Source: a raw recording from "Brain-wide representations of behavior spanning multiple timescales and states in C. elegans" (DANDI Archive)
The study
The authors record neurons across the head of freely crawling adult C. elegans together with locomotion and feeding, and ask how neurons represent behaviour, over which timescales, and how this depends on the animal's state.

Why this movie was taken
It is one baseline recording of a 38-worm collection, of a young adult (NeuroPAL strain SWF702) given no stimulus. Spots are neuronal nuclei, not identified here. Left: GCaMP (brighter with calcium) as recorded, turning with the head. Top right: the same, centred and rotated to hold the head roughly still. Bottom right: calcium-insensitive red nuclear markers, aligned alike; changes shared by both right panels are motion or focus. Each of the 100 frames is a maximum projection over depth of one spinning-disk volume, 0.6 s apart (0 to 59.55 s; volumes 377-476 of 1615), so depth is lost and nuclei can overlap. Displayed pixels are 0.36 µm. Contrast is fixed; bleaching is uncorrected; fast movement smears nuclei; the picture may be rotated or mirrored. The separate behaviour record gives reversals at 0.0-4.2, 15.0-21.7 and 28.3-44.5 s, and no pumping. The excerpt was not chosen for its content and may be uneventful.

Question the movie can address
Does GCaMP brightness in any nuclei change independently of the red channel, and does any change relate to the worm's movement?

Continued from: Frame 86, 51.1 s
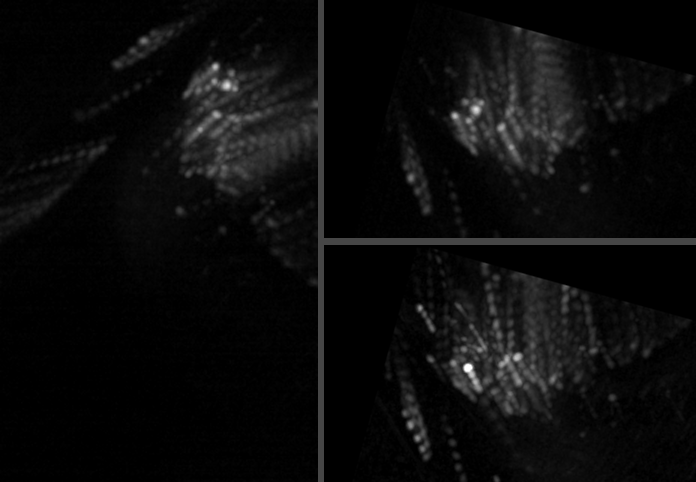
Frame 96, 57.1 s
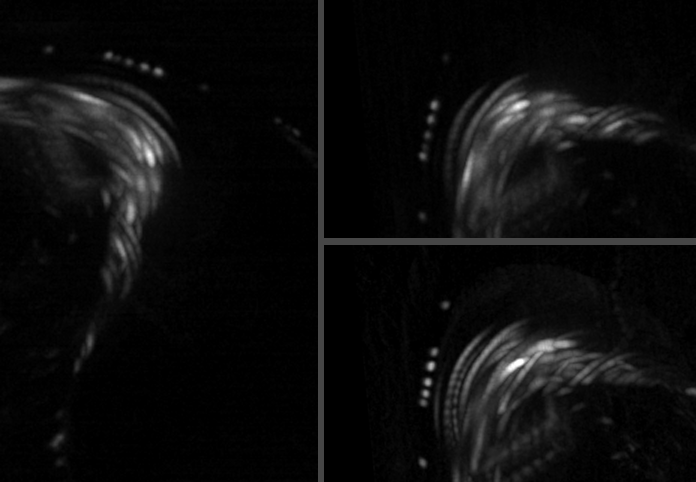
The worm coils and then throws its head out to the other side. At 51.7 s its tapering tail, with compact ganglia and the beaded cord leading to them, lies in view with the head, and the cord then stays along the dorsal-looking side. The ventral-looking bend travels backward, as expected in forward crawling: the row still curves around the inner side at 52.9 s, but the adjoining neck is nearly straight by 55.9 s. From 56.5 to 57.1 s the nose sweeps away from the edge neuron's side, so dorsal head and neck muscle is probably contracting hard. No reversal is recorded.

A neuron just behind the edge neuron on the same ventral-looking edge more than doubles in GCaMP between 54.7 and 55.9 s, with a smaller rise in red, just before this dorsal swing. The edge neuron is the separate nucleus ahead of it and keeps fading, to little more than half its red level, its lowest so far, about 11 s after reversal. That leaves its reversal link intact.

The nose-side turn neuron is bright at 52.9 s, weaker at 54.7 s and bright again at 55.9 to 56.5 s, so it may accompany head swings of either direction. At 57.1 s arcing streaks in both channels preclude any calcium reading.

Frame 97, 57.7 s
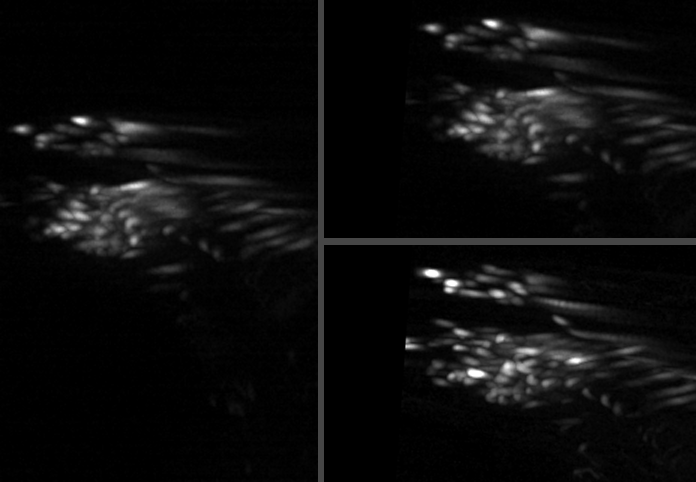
The worm finishes a sharp swing away from the edge neuron's side, with no reversal recorded: its nose has turned through roughly 150 to 180 degrees since 55.9 s. The arcing tracks of its nuclei give way to sharp nuclei alongside long, nearly straight streaks, so the head has probably stopped rotating while worm and tracked field still move lengthwise during the volume. This is a deep, probably dorsal turn, unlike the three ventral-looking ones that followed reversals.

A compact group of about a dozen nuclei now lies across a dark gap from the dense ganglia, on the ventral-looking side. It is most likely the worm's own tail: a single leading nucleus, a close pair behind it and two bright nuclei farther back repeat the arrangement of the tail ganglia seen at 51.7 s. The coiled worm has therefore brought head and tail side by side. The brightest tail nuclei were also bright then, so nothing here shows a change in their calcium.

In the head, the edge neuron can still be made out with only moderate GCaMP against clear red. The neuron just behind it is drawn into a bright streak, so its high calcium probably continues, but smearing prevents a measure of it.

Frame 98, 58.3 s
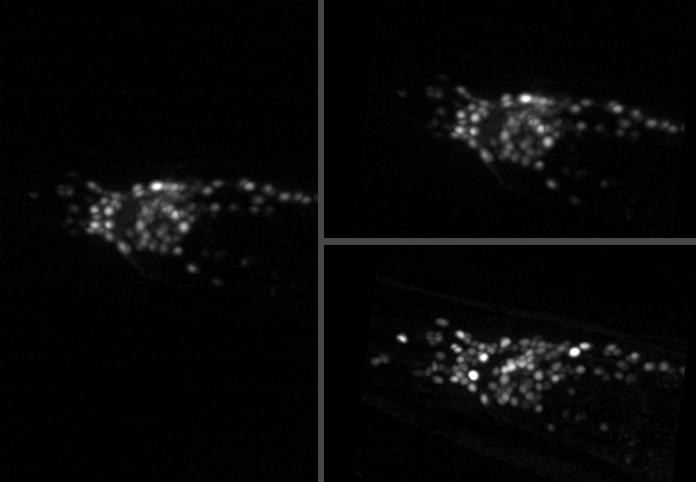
The worm has briefly steadied its head after the rapid swing. Its neck is almost straight, and the trailing row lies along the same edge as the edge neuron. The nuclei are now sharp, and the tail group across the gap has left view in both channels within 0.6 s. That suits the worm crawling away from its own tail, as its mean forward speed over these last 3 s, about 0.11 mm/s, is the fastest in the excerpt.

The brightest GCaMP nucleus is the neuron just behind the edge neuron on the ventral-looking edge, with modest red. It has stayed high since 55.9 s, through the dorsal-looking swing and into this straight posture. It was inconspicuous during the three reversals, so it may belong to the swing or to fast forward crawling. The edge neuron lies just ahead of it, clear in red but with GCaMP only about half that level, among its lowest values. Almost 14 s after the last recorded reversal, its calcium has cleared, as expected of a reversal-linked cell.

A rear neuron also stands out in GCaMP, compatible with its tentative forward link. The nose-side turn neuron has dropped by about a third since 56.5 s.

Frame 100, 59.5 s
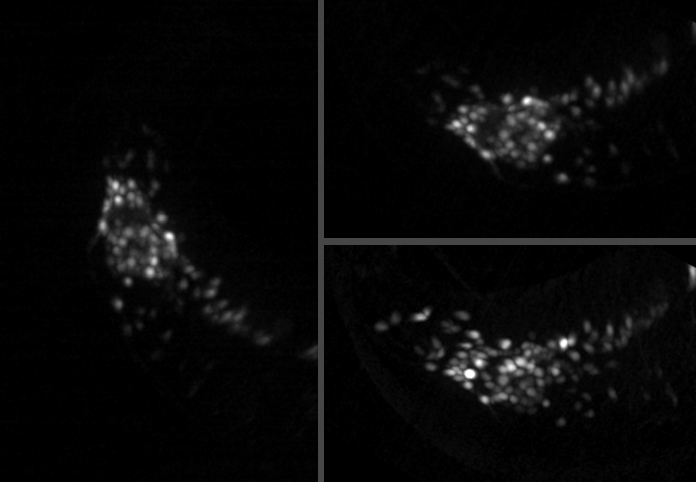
The worm sweeps its head into another ventral-looking bend as the recording ends, with no reversal recorded. Its nose swings roughly 70 to 80 degrees toward the edge neuron's side, and its neck, almost straight at 58.3 s, curves with the trailing row inside by 59.5 s. Because nose and neck bend together, ventral muscle is probably contracting along both. The very bright cluster farther down the body re-enters in both channels, so it does not report calcium.

The neuron behind the edge neuron stays very bright in GCaMP through 58.9 s and is slightly dimmer at 59.5 s. It has now been high through a dorsal-looking swing and into a ventral-looking one, so bend direction alone explains it poorly. The edge neuron remains low, with red still clear. Its rises in the second and third reversals and its slow falls after all three now make a consistent reversal link, with no sign of activity outside reversal except the decay that follows.

The rear neuron remains prominent in this ventral-looking bend, favouring forward movement over dorsal bending. The nose-side turn neuron fades to an inconspicuous level by 59.5 s although the head is swinging ventrally, so a ventral bend by itself does not drive it.

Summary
Head neurons select a motor state, and motor neurons turn it into muscle bends; calcium entering active neurons also reaches the nucleus, where GCaMP reports it slowly. The worm reversed at 0.0-4.2, 15.0-21.7 and 28.3-44.5 s. Each reversal ended in a deep bend toward the trailing row of nuclei, probably ventral-cord motor neurons, so these were probably ventral turns. A shallower or deeper opposite bend and forward crawling followed. During the third reversal, bends travelled toward the head; at 44.5-45.1 s the turn began at the nose and spread backward. At 56.5-57.7 s, without a recorded reversal, the coiled worm threw its head the other way, probably dorsally, and came to lie beside its own tail.

The edge neuron was bright in all three reversals, faded over about 5 to 10 s after each, and rose again within a second or two of the second and third. The neuron on the gap's rear border followed the same course. A nose-side neuron brightened about a second after each reversal ended, and the nose-side group as a whole was dimmest late in reversals. The bright edge nucleus from 55.9 s is a different cell just behind the edge neuron.

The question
Yes, for a few neurons. The edge neuron's GCaMP, relative to its red, was at least 1.3 at times in the first and third reversals, about 0.7 just before the second and third, and about 0.5 at the end. It stayed high through both bend directions and a straight neck, which ties it to reversal rather than posture. The gap-border neuron changed in parallel. The nose-side group did the opposite: its GCaMP relative to red was about 0.3 to 0.4 late in reversals and 0.65 to 0.75 at 27.1 and 50.5-56.5 s. The rear neuron's link to forward crawling is weaker, because its red varies too, and the neuron behind the gap-border pair changed only with red. Bleaching cannot explain opposite trends. Three reversals, crowded projections, smearing, clipped brightness in the brightest cells and unidentified neurons prevent a full account of the population or proof of causation.

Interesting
1. The edge and gap-border neurons' calcium outlasts each reversal by several seconds. They could carry the reversal state into the turn, as persistent activity, or reflect slow nuclear calcium clearance. I am confident of the delay, not its cause. NeuroPAL identification, cytoplasmic GCaMP or voltage imaging, and inhibition at reversal end would separate these.

2. All three reversals end in a bend toward the same side, and a nose-side neuron brightens 0.6 to 1.2 s after each. Reversal and turn circuits may be coupled, with a directional bias. The repetition is clear, but ventral is inferred, three is few, and the cell is matched by position only. It also brightened again around the dorsal-looking swing at 55.9-56.5 s, yet stayed dim in ventral-looking bends during reversal. In other work, RIV, SMB and SAAD are active in turns (PMC10617738); identifying this cell, then silencing it at reversal end, would test its role.

3. A neuron just behind the edge neuron more than doubled its GCaMP by 55.9 s, just before the sharp swing, and stayed high to the end, having been inconspicuous in all three reversals. It may drive or sense large head swings, or follow fast forward crawling. With one event, confidence is low; tracking it in three dimensions against head angle and velocity, then stimulating it, would test this.

